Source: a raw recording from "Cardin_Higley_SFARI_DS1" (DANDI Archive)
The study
MeCP2 regulates gene expression; its loss causes Rett syndrome and its excess causes MECP2 duplication syndrome. The authors image the neocortex of awake, head-fixed mice to compare large-scale activity in control, MeCP2 knock-down and MeCP2 overexpression animals (CRISPR).

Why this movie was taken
It is one of many recordings, from a control female (mouse 02), and was not chosen for its content. Dorsal neocortex, both hemispheres from above, possibly rotated or mirrored. Widefield GCaMP (470 nm excitation) brightens with pooled activity of many cells per pixel; the authors corrected for blood flow. Left: fluorescence, fixed contrast. Right: dF/F against each pixel's mean in this clip, smoothed, black -1.5% to white +2.3%; a steady level therefore looks grey. Midline and rear-vein changes are likely residual blood signal; mottling is noise. The clip is 59.7 s, 200 frames, about 0.3 s apart, each averaging 3 raw frames (10 Hz), cut from a longer session; brief events are blurred. No motion or bleaching correction was made for this clip. No stimulus is listed. Wheel speed is 0 in every 2 s bin; face movement ranges from 15 to 40 on a 0-100 session scale. Spatial scale not recorded.

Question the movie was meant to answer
How does activity across the dorsal cortex vary over time and space in an awake control mouse, and does it vary with face movement?

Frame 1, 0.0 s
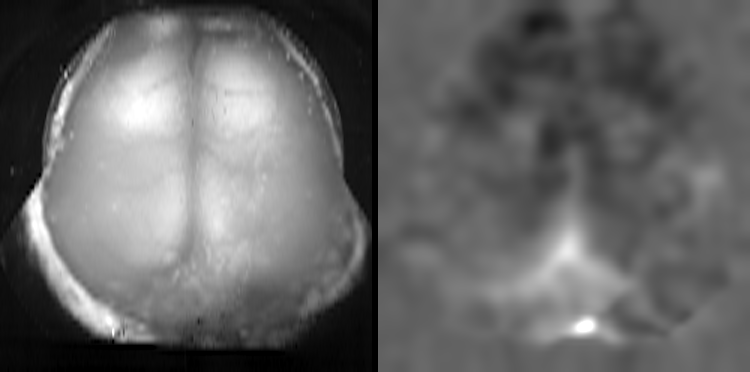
The system is the dorsal neocortex of an awake, stationary mouse: two hemispheres of layered excitatory and inhibitory neurons, with frontal and motor areas toward the narrow end and, by the usual anatomy, somatosensory areas behind them and retrosplenial and visual areas at the rear. When neurons spike or receive strong synaptic input, calcium enters and GCaMP brightens, so each pixel pools many cell bodies, dendrites and axons. In other work, callosal axons and shared thalamic and neuromodulatory input tend to make the hemispheres rise and fall together, and facial movement often accompanies broad cortical activation. The recording asks whether this control brain shows such coupling without running, a baseline for altered MeCP2 dosage.

At this moment the cortex is in a fairly quiet state. Frontal and medial cortex on both sides sits below its own clip average, while most lateral and posterior cortex lies near average, with only a weak lateral patch raised on one side. The bright frontal patches in raw fluorescence probably reflect indicator expression and optics more than current firing. The strongest dF/F signal forks along the rear midline, matching the sagittal sinus and its branching into the transverse sinuses, so it is probably residual blood signal rather than neuronal activity.

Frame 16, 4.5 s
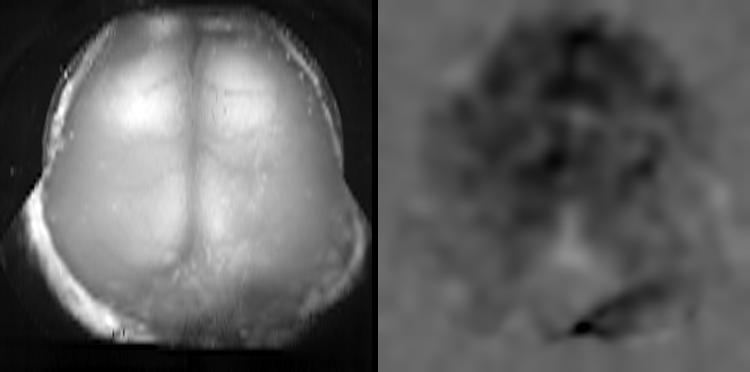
The cortex produces one brief, bilateral activation, then a weaker one, and settles into a deeper quiet state. By 0.6 s, medial posterior cortex on both sides of the midline, probably retrosplenial and adjoining parietal areas, rises about 1% above its clip average while the most frontal cortex stays low; by 1.2 s the rise is gone. Its spread well beyond the sinus suggests pooled neuronal calcium, probably synchronised by callosal or shared thalamic input, although its centring on the midline leaves room for a blood contribution. A rise of about half that size follows at 2.1 s. Face movement averages 32 over the first 2 s and 24 over the next, so the stronger event falls in the more active period, but 2 s averages cannot show which came first.

By 4.5 s the low signal extends from frontal into central cortex in both hemispheres, consistent with reduced spiking and synaptic drive across motor and somatosensory areas. The forked midline signal is strongest with the two cortical rises, yet stays high until 3.6 s while flanking cortex is near average, so much of it is probably vascular. The abrupt darkenings at the rear edge at 1.8 and 3.6 s are more likely blood or movement than neuronal silencing.

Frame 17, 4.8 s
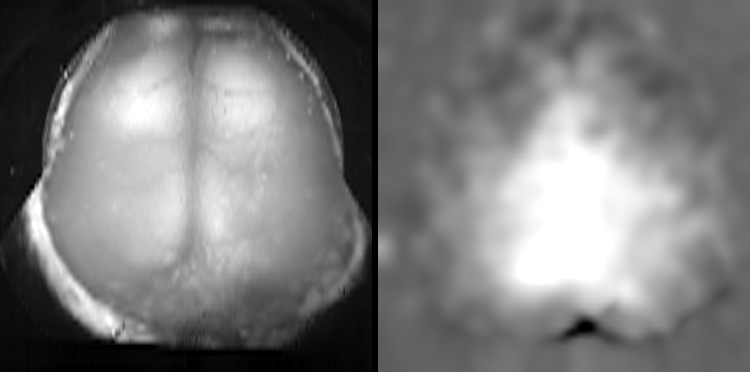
The cortex breaks out of its quiet state in a large, synchronised activation centred on medial posterior areas, probably retrosplenial and adjoining parietal and medial visual cortex. Within one 0.3 s frame the flanks of these areas go from about 0.5% below average to about 2% above it in both hemispheres, with a weaker rise reaching forward along the midline, probably into medial motor cortex, and outward into lateral areas. Frontolateral cortex only recovers to about average, so recruitment is graded rather than uniform.

Blood volume usually changes over a second or more, so this abrupt rise, well beyond the sinus, favours calcium entry into many neurons firing together, though some residual blood or movement signal may add to the midline. Shared thalamic drive and callosal or association axons could synchronise it, but the sampling is too coarse to show where it began. It resembles the 0.6 s event but is twice as strong, suggesting a recurring medial network. Face movement averages 35 over the 2 s that contain it, up from 24 in the 2 s before, so facial movement or the arousal that goes with it may accompany the burst.

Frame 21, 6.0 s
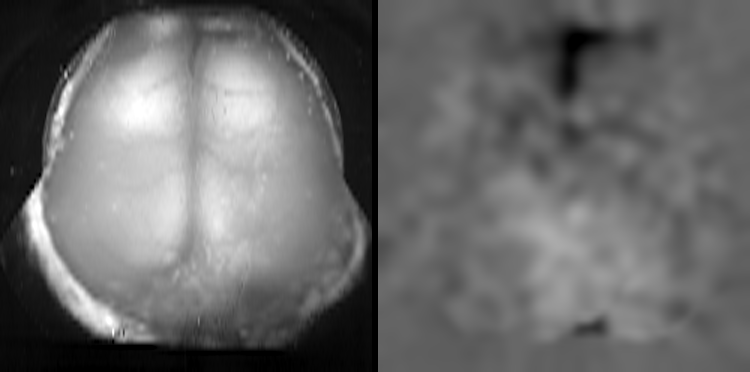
The activation strengthens, peaks and collapses within about a second. By 5.1 s medial posterior cortex reaches about 2.7% above average and lateral areas of both hemispheres, probably parietal and posterior somatosensory cortex, about 1.5%, while the forward arm along the midline weakens. Medial and lateral cortex peak in the same frame, so the apparent outward spread is mainly growth in strength; drive shared by both, perhaps thalamic or neuromodulatory, explains it more simply than slow spread along association axons. By 5.4 s the strong zone shrinks back toward medial posterior cortex, and by 5.7 s about a third of the rise remains.

At 5.1 and 5.4 s the front of the active zone is brighter on both flanks than over the midline, which strengthens the neuronal reading and weakens a sinus source. Because GCaMP outlasts spiking, the synchronised firing probably subsided before the signal did. By 6.0 s frontal and central cortex is again at or slightly below average, with posterior cortex slightly raised.

From 5.1 s a narrow, branched dark signal deepens along the frontal midline, probably vascular: its vein-like shape and slower course argue against frontal neuronal silencing.

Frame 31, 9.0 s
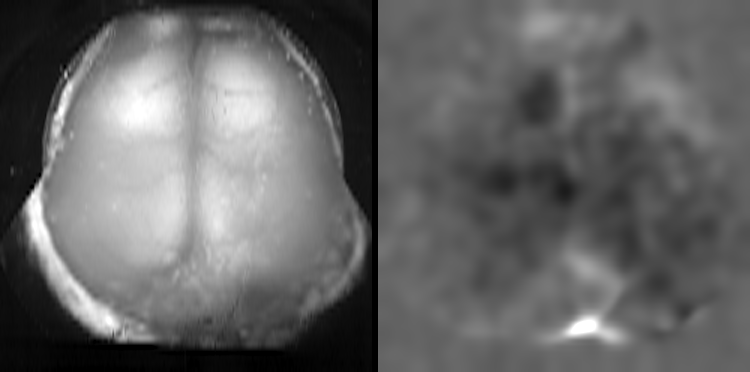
Frontal cortex drops into a brief, deep trough in both hemispheres, then largely recovers. After a milder frontal and central dip at 6.6 s and a return toward average by 7.5 s, probable motor areas fall again at 8.1 s and pass the -1.5% display limit by 8.4 s, with the dip grading into central, probably somatosensory, cortex. By 9.0 s most frontal cortex is near average, with small low patches remaining frontally and centrally.

The breadth and bilateral symmetry suggest that many neurons lost excitatory drive together, perhaps through a shared thalamic or neuromodulatory change. Recovery within 0.6 s favours neuronal calcium over slow blood volume, though residual blood or movement signal could deepen the dip. Posterior cortex falls much less, so frontal and posterior networks can fluctuate separately.

The frontal midline flips from dark at 6.0 s to bright at 7.5 s without matching flanking cortex, supporting its vascular reading; the rear-edge flare at 9.0 s is probably also non-neuronal.

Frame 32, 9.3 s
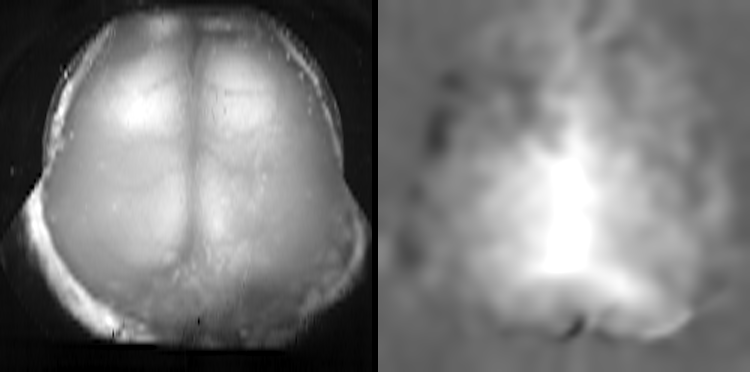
Medial posterior cortex fires a second large, synchronised burst, 4.5 s after the first. Within one 0.3 s frame, probable retrosplenial and adjoining parietal and medial visual areas go from slightly below average to strongly raised in both hemispheres, with an arm reaching forward along the midline, probably into medial motor cortex. The rise fades laterally, and most frontolateral cortex stays near average, so the same medial network seems to be recruited again, probably through shared thalamic input and callosal axons.

Both bursts follow widespread low activity, which might reflect neurons recovering excitability together, but two cases cannot establish that.

The part beyond the display limit is a narrow midline strip, and a bright arm follows the transverse sinus on one side, so blood or movement probably adds to the peak. The broad flanking rise is better evidence of neuronal calcium. The rear-edge flare has meanwhile given way to a small dark spot, supporting its non-neuronal reading.

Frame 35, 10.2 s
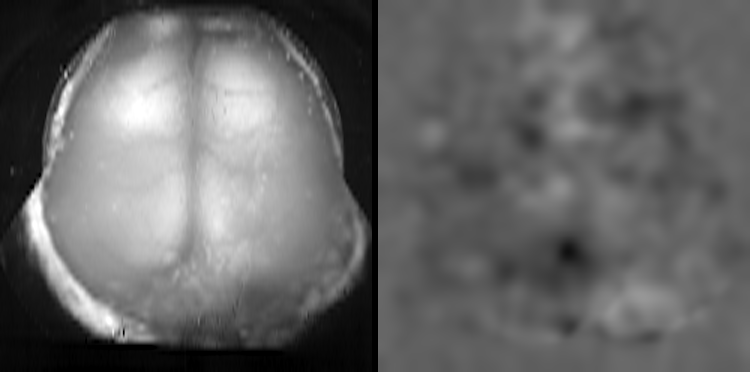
The second burst strengthens, peaks and ends within about a second, repeating the course of the first. By 9.6 s medial posterior flanks reach about 2.4% above average and lateral cortex about 1.4% in both hemispheres, probably across retrosplenial, parietal and medial visual cortex. Frontal cortex joins only weakly, with small patches staying low. Midline, flanks and lateral cortex all peak in this frame, so the widening is mainly growth in strength and points to shared thalamic or neuromodulatory drive rather than a visible spread sideways. The broad bilateral peak makes a mainly vascular source less likely than the strip at 9.3 s implied. Face movement averages 35 over these 2 s, against 19 in the 2 s before, as high as around the first burst.

By 9.9 s only a moderate rise remains, and by 10.2 s most cortex is near average. So fast a fall suggests that firing stopped soon after the peak, perhaps through recruited inhibition, since GCaMP decay outlasts spiking.

The oblique streak at 9.9 s and the dark spot near the sinus fork at 10.2 s are probably vascular. Medial posterior cortex around that spot is slightly low, which could be post-burst quiet or residual blood signal.

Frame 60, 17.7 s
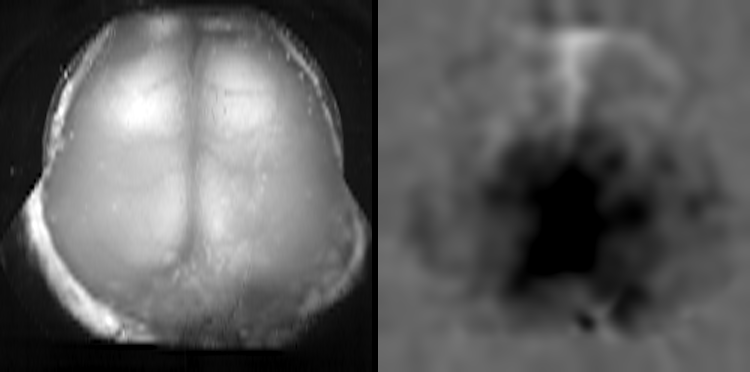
Medial posterior cortex alternates between repeated low states and a third synchronised burst. Probable retrosplenial, parietal and medial visual areas fall below average on both sides from 10.5 s and are deepest at 12.3 s, as the rear edge flares. By 12.9 s these areas rise to about 1.4% above average in both hemispheres, with lateral cortex at 0.8%; by 13.2 s the rise extends into frontal cortex, and by 13.8 s posterior cortex is back to average. Frontolateral cortex then stays raised to about 15 s while posterior cortex sinks again. A weak rise at 16.2 s is followed by a deeper bilateral low by 17.7 s.

Face movement averages 22 before the burst, 33 in the 2 s containing it, and 16 to 19 afterwards, so posterior firing again goes with facial movement or shared arousal drive, while the frontal rise outlasts it. The broad flanking lows are consistent with many neurons losing synaptic drive together, perhaps through a pause in thalamic input or local inhibition.

The core is less certain: at 13.5 and 15.3 s it is a narrow strip that bends obliquely like the sinus branch, so it is probably largely vascular. The bright frontal midline during the dips suggests shifting blood or slight brain movement.

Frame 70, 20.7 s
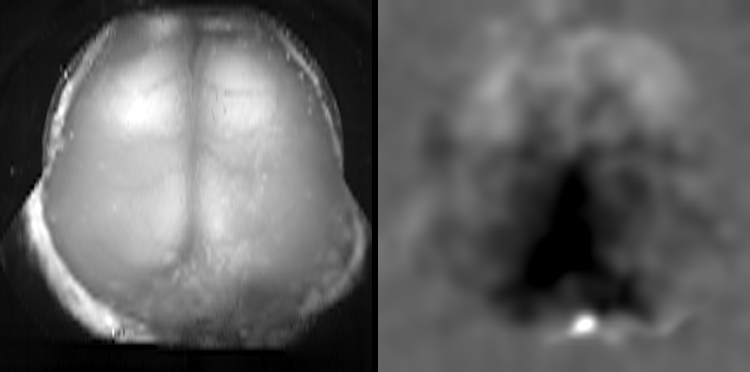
Frontal and posterior cortex now move in opposite directions. Frontolateral cortex, probably motor areas, becomes more active in both hemispheres, while medial posterior cortex stays deeply low. The frontal rise is faint at 18.3 s, fades at 18.6 s, returns by 18.9 to 19.2 s stronger on one side, forms matching bilateral patches by 19.8 to 20.1 s, and persists more diffusely at 20.7 s. Shared thalamic or callosal drive could pair these patches. Face movement averages only 18 over 18 to 20 s, so they do not need strong facial movement. They lie away from the midline vessels, favouring neuronal calcium, and their symmetry argues against a simple sideways shift, though not against a focus change.

The posterior low is broad at 18.0 to 18.3 s, weakens by 19.5 s, widens again at 20.1 s and narrows to a midline wedge by 20.7 s. These changes in its flanks suggest fluctuating synaptic drive. The persistent core falls more than 4% below average, over three times as far as the flanks, which fits a large blood contribution. The rear edge flips from dark to bright independently of the posterior low, so it is probably non-neuronal.

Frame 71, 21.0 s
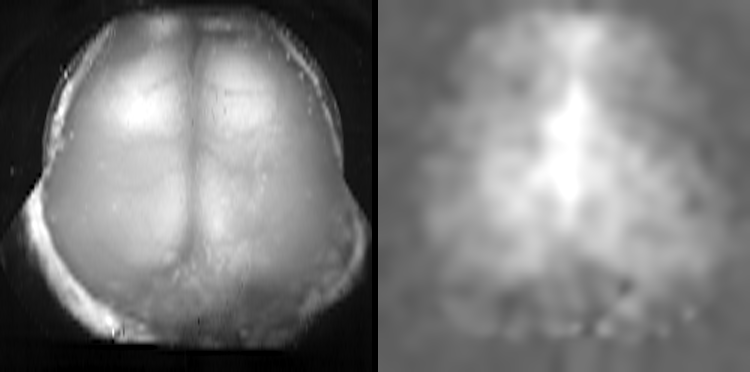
Cortex on both sides switches abruptly from the split frontal-posterior state into a fourth large, synchronised activation. Within one 0.3 s frame, medial posterior cortex goes from about 0.8% below average to 1.4% above it, and probable parietal and somatosensory areas rise with it in both hemispheres; frontolateral cortex, already raised, stays so. The peak lies further forward than in the first two bursts, along the central and frontal midline beside probable medial motor cortex, while the rearmost cortex only returns to about average. Shared thalamic or neuromodulatory drive, with callosal coupling, could recruit so many neurons together. This time only posterior cortex was low beforehand, so a global quiet state is not required.

Face movement averages 32 over these 2 s, up from 18 in the 2 s before, so the burst again belongs to a period of more facial movement. The broad flanking rise favours neuronal calcium, but the saturated midline strip may include blood signal. The rear-edge flare vanishes in the same frame, so a small movement could also contribute.

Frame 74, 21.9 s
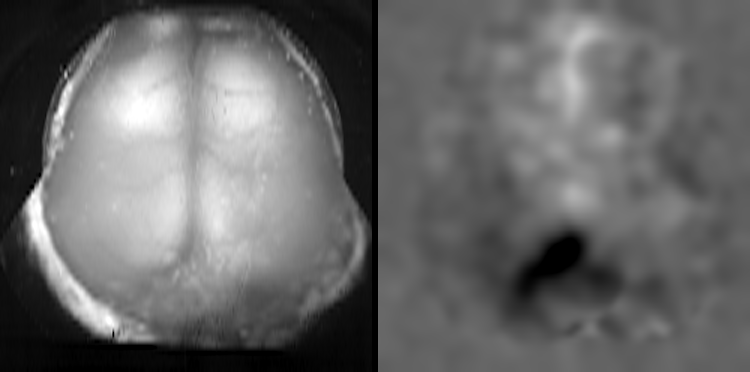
This burst collapses within about a second, like those before it. By 21.3 s the midline strip has lost its saturated peak, while probable parietal and posterior somatosensory cortex on both flanks stays raised. This broad bilateral remainder is the better evidence of neuronal calcium. By 21.6 s the rise is weak and patchy, and by 21.9 s most lateral cortex is near or slightly below average, so synchronised firing probably ended soon after 21.0 s, with GCaMP decay prolonging the signal. A thin rise persists along the frontal midline, where blood signal cannot be excluded.

As the burst fades, a dark signal grows at the sinus fork from 21.3 s, extends along both branches and passes the display limit by 21.9 s, strongest on one side. Its vessel-like shape suggests blood rather than silenced neurons. The same branch was already dark in the seconds before the burst, so the activation probably masked a slow vascular low for less than a second rather than creating it.

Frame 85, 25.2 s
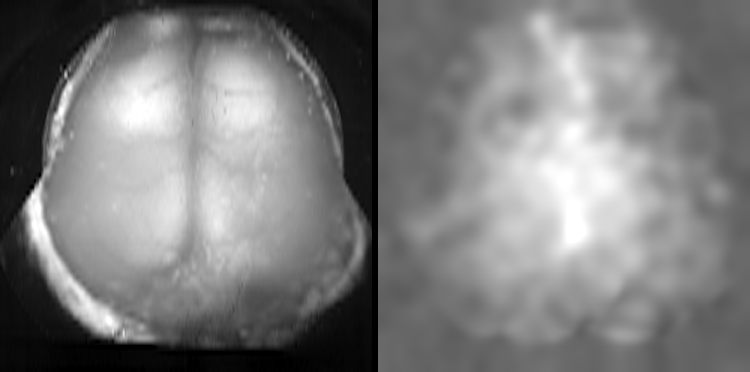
The cortex passes through a shifting low state and then fires a fifth synchronised burst, which follows a frontal activation. Probable motor areas rise on both sides at 22.5 s, then lose that activity by 23.1 s. At 23.4 s central and posterior cortex is low in both hemispheres, and by 24.0 s the low is centred on frontal and central cortex. From 24.3 s matching frontolateral patches rise, reaching about 0.9% above average at 24.9 s while posterior cortex is still slightly low. At 25.2 s medial, parietal and somatosensory cortex rises together to join them, so about three quarters of dorsal cortex is raised. Frontal neurons may receive thalamic or neuromodulatory drive before it reaches posterior areas, although separate inputs would look the same.

Face movement averages 30 over 24 to 26 s, against 18 in the 2 s before. The burst again follows low posterior activity, consistent with rebound excitability but not proof of it.

The sinus branch flips from dark at 23.4 s to a bright streak at 24.0 s, and a sharp-edged frontal line comes and goes, so blood or slight brain movement probably contributes near the midline.

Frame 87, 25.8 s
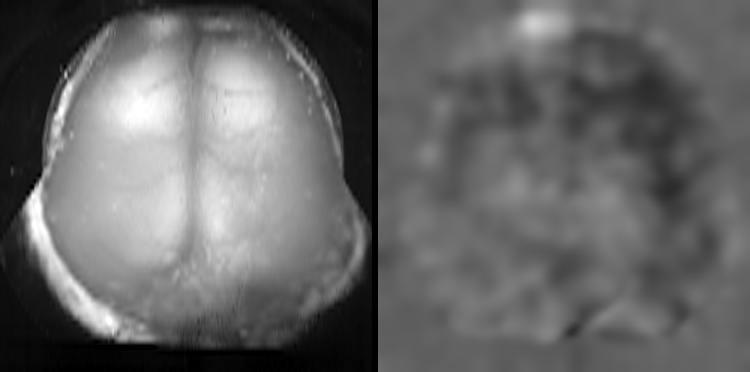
The fifth burst collapses from front to back, leaving frontal cortex quieter than average. By 25.5 s probable motor areas in both hemispheres have dropped below average, while parietal, posterior somatosensory and visual areas stay moderately raised. By 25.8 s posterior cortex is near average, and the frontal low is broader, reaching back along the lateral cortex of one hemisphere. Motor areas became active before the posterior burst and also fell first, so their input probably ended earlier, or recruited inhibition reached them first. The lateral asymmetry shows that the hemispheres need not settle identically.

The frontal fall of about 1% within 0.3 s is fast for GCaMP decay, so a movement or blood signal may exaggerate it. The lingering posterior flanks are better evidence of calcium. The curved streak at 25.5 s is probably vascular, and the sharp paired dark and bright rear edge at 25.8 s suggests slight movement.

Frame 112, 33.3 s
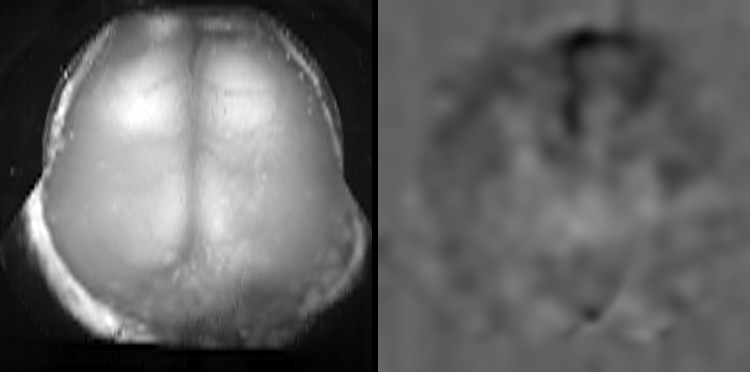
The medial posterior network alternates between low states and two brief activations, the second a sixth burst. At 27.0 s frontal, central and lateral cortex is broadly low in both hemispheres, and by 28.2 s the low is concentrated posteriorly. By 28.8 s posterior and parietal cortex on both sides is about 0.9% above average, and by 29.4 s this has gone. A deeper low at 31.2 to 31.8 s is stronger in one hemisphere. The rear edge flares at 32.4 s, and by 32.7 s medial posterior cortex in both hemispheres reaches about 1.7% above average and lateral cortex 1.0%, while frontolateral cortex stays near average. By 33.3 s most of it has decayed, leaving posterior cortex slightly raised and frontal cortex mildly low.

Face movement averages 19 during the first low, 33 around the 28.8 s rise, 15 during the second low and 31 around the 32.7 s burst. The two signals therefore rise and fall together, consistent with arousal-linked thalamic or neuromodulatory drive.

The broad flanks favour neuronal calcium. The dark posterior wedge and oblique streak follow the sinus, so blood or slight brain tilt probably shapes the midline.

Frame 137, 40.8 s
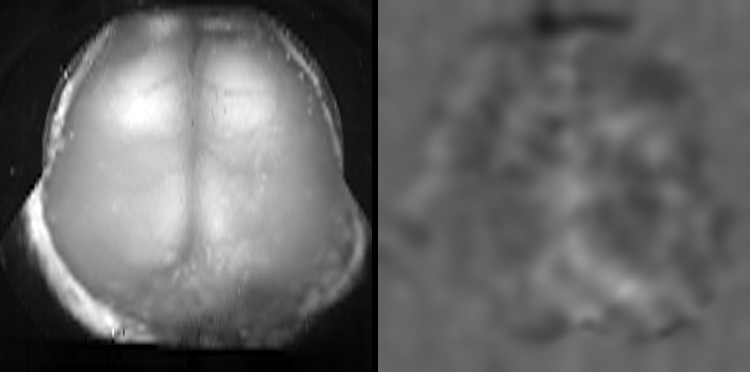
The cortex dips into another low state, then fires two synchronised bursts about a second apart. Mildly raised lateral and central cortex at 34.5 s gives way to a widespread low at 35.7 s, broadest at 36.9 s. By 37.2 s the low is concentrated in probable motor areas of both hemispheres, while posterior cortex is near average. By 37.8 s probable retrosplenial, parietal and somatosensory areas jump to about 1.2% above average on both sides, fall back by 38.4 s, and burst again at 39.0 s to about 1.4% while frontolateral cortex is slightly low. This second burst fades slowly, so posterior cortex is still raised at 39.9 s and near average by 40.8 s. Repeated or longer input could prolong it, since each earlier burst ended within about a second.

Face movement averages 36 and 33 over these two bursts and falls to 26 as activity subsides. It is also 33 at 34 to 36 s, when cortex rises only weakly, so facial movement does not guarantee a burst.

At 37.2 s the deepest darkness is a narrow midline strip, paired with a bright oblique sinus streak, so blood or slight tilt probably exaggerates the frontal trough.

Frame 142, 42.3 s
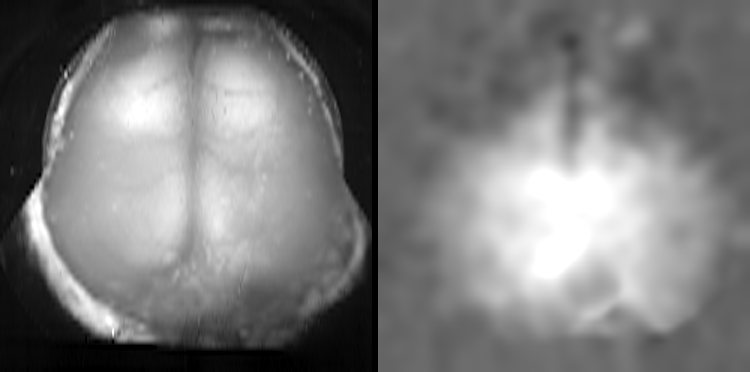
Medial posterior cortex fires a ninth large, synchronised burst, again from a mildly low state. From 41.1 to 41.7 s, central and lateral cortex is slightly below average in both hemispheres. By 42.0 s, probable retrosplenial, parietal and posterior somatosensory areas rise together, strongest along the midline, and by 42.3 s they peak at about 1.9% above average medially and 1.0% laterally. Medial and lateral cortex reach the same fraction of their peaks at 42.0 s, so they are recruited together within 0.3 s, as shared drive would do. Probable motor areas stay near average, so recruitment is mainly posterior.

The front of the peak has a lobe on each flank while the frontal midline turns dark, which favours pooled neuronal calcium over a sinus source.

The rear edge flares at 41.7 s, one frame before the burst, as it did at 9.0, 20.7, 32.4 and 38.7 s. Face movement averages 38 over 42 to 44 s, up from 26. A small facial or body movement may therefore accompany many bursts, through arousal or as an added artefact. Other bursts, at 4.8, 25.2 and 37.8 s, had no bright flare just before them.

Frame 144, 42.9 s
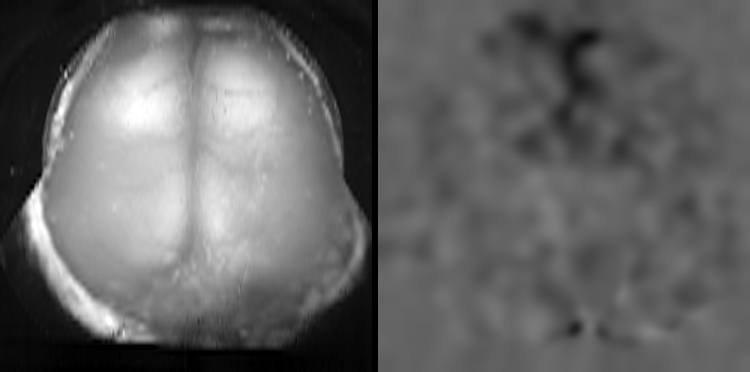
This burst ends within 0.6 s, repeating the rapid collapse of most others. By 42.6 s, probable retrosplenial, parietal and posterior somatosensory areas keep only a moderate, broadly bilateral rise, and by 42.9 s they are near average. Synchronised firing probably stopped around the peak, perhaps through recruited inhibition or loss of thalamic drive, with GCaMP decay supplying the brief remainder. Frontal and anterior central cortex ends mildly low, including small paired patches beside the midline. This may be reduced synaptic drive, but the patches are faint and seen in one frame.

The oblique streak left at 42.6 s follows a sinus branch and underlies the rear lobe of the 42.3 s peak, so that lobe was probably partly vascular; the broad flanks remain better evidence of calcium. The frontal midline darkens into a branched, vein-like shape at 42.6 s, as it did after the first burst. Since it was already dark during this burst, slight movement or an early blood change is likelier than neuronal silencing.

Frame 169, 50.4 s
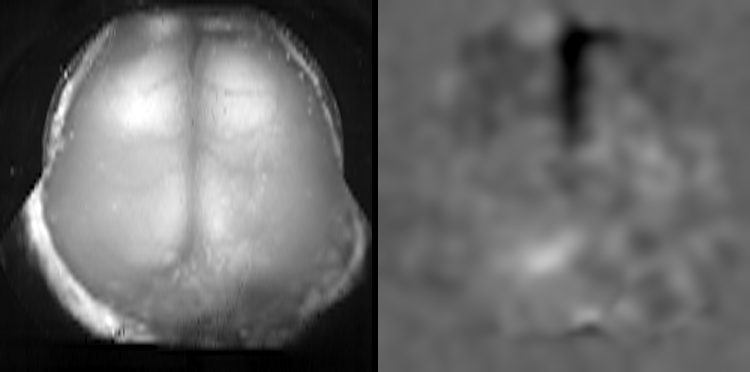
The cortex drops into its broadest low state, then alternates between moderate activations and lows that involve different regions. By 43.5 s about three quarters of dorsal cortex, frontal and posterior, is more than 0.5% below average, as if shared excitatory drive were withdrawn everywhere after the burst. Posterior cortex rebounds by 44.1 s, more in one hemisphere. By 45.3 s probable motor areas are raised on both sides while central and lateral posterior cortex is low, away from the midline vessels, so neuronal frontal-posterior opposition is plausible, although rear-edge darkening suggests movement too.

A weak posterior rise follows at 46.8 s, and at 48.0 to 48.3 s probable somatosensory and parietal cortex reaches about 0.9% above average in both hemispheres, fading by 48.9 s. A broad low follows at 49.5 s; frontal cortex stays low to 50.1 s and most cortex is near average by 50.4 s.

Face movement averages 39 at 46 to 48 s and 30 at 48 to 50 s, so strong facial movement here goes with only modest cortical rises. The oblique sinus streak brightens with a dark frontal midline at 43.8, 46.8 and 50.4 s, which suggests blood or slight tilt rather than firing.

